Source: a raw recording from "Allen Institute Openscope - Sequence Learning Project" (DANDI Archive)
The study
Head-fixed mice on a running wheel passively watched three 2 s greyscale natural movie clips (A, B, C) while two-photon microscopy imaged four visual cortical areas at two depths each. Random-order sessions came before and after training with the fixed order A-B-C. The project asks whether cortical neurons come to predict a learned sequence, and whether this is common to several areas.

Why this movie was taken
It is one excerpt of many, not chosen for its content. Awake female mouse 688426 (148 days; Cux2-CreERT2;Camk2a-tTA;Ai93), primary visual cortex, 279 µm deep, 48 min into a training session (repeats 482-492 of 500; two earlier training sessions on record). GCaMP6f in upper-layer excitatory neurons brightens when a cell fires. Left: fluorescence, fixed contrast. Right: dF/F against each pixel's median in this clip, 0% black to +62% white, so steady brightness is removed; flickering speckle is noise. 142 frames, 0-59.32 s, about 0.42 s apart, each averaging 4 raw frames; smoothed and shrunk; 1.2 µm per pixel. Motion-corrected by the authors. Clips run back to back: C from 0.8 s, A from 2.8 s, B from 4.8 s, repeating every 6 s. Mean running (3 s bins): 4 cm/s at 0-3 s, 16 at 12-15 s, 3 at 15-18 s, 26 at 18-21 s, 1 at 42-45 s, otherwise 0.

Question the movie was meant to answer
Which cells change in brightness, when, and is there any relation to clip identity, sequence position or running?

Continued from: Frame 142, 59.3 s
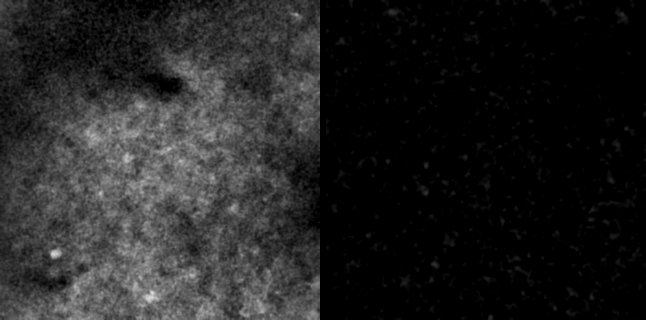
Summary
Upper-layer excitatory neurons of primary visual cortex combine visual input with local, feedback and arousal signals, and GCaMP6f reports their bursts as calcium rises. Here they fired sparsely and in turn. Most somata brightened briefly and cleared within about a second, while a few stayed raised for seconds, probably through continued spiking.

The population nevertheless had a rhythm. In all nine complete B passes, the number of raised cells peaked 1.0-1.5 s into B, strongly at 18.1, 24.0 and 42.1 s and weakly at 11.8 and 54 s. Diffuse fluorescence rose there in eight of the nine. Broad activity also occurred in C at 13.5-14.7 s and, most extensively, at 43.8 s, and in A at 16.0 s.

Near-silence came at 28.6, 40.4, 41.2, 53.4, 54.7, 58.5 and 59.3 s, mostly from late A to early B. The mouse stayed still for most of the recording, so the network switched between these states without locomotion. Steadily visible structures kept their sharpness, so focal shifts probably explain little of the turnover.

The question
Partly answered. At population level, activity was tied to mid-B. In a random-order session from the same mouse two days earlier, both measures rose at that moment in all seven B presentations, and not consistently in A, C or grey. This favours B's images over its place in the order. The moment was chosen from this clip, and the effect was absent in a first-day clip in which the mouse ran throughout, so it needs testing on all repeats.

Single cells were unreliable. The soma beside the steady lower-left cell fired only in B, at 11.8, 18.1 and 29.9 s. A right-sided soma was raised in four consecutive Bs (16.8-36.2 s), sometimes starting in A. A lower-right soma fired 0.8-0.9 s into C at 1.7 and 49.6 s, and weakly in two other Cs, but also in A and B. Four co-active right-half cells at 16.4 s and long firing at 33-39 s belonged to different neurons, so no lower-right soma was reliably A-driven. Running gave no simple effect: three active cells at 19.4 s in the fastest bin, many at 24.0 s at rest. Prediction was not shown.

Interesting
1. Some activity outlasts its clip. One lower-right soma stayed raised for about 6 s, from 33.2 to 39.1 s, across A, B and C. This could reflect recurrent drive or a trace linking successive clips. I am fairly confident it spiked repeatedly, but not about its role. Spike inference across all 500 repeats, compared with random-order sessions, would test this.

2. The mid-B response is stable in time but not in membership: largely different cells join each pass. B's images may deliver a common drive, seen in the neuropil, that tips whichever neurons are near threshold. Yet diffuse dF/F was low while two somata fired strongly at 32.4 and 52.2 s, so single cells can burst without it. Confidence is moderate for the timing and low for the mechanism. Pupil, running and axial-motion traces across all repeats could separate visual drive from arousal.

3. The lower-left soma stays bright at the same position throughout, without a clear transient. It could fire tonically, or be overfilled with sensor and poorly responsive. The steadiness is clear; its cause is uncertain. High-resolution z-stacks for nuclear filling, and its responses in other sessions, would help, and targeted electrical recording would be decisive.

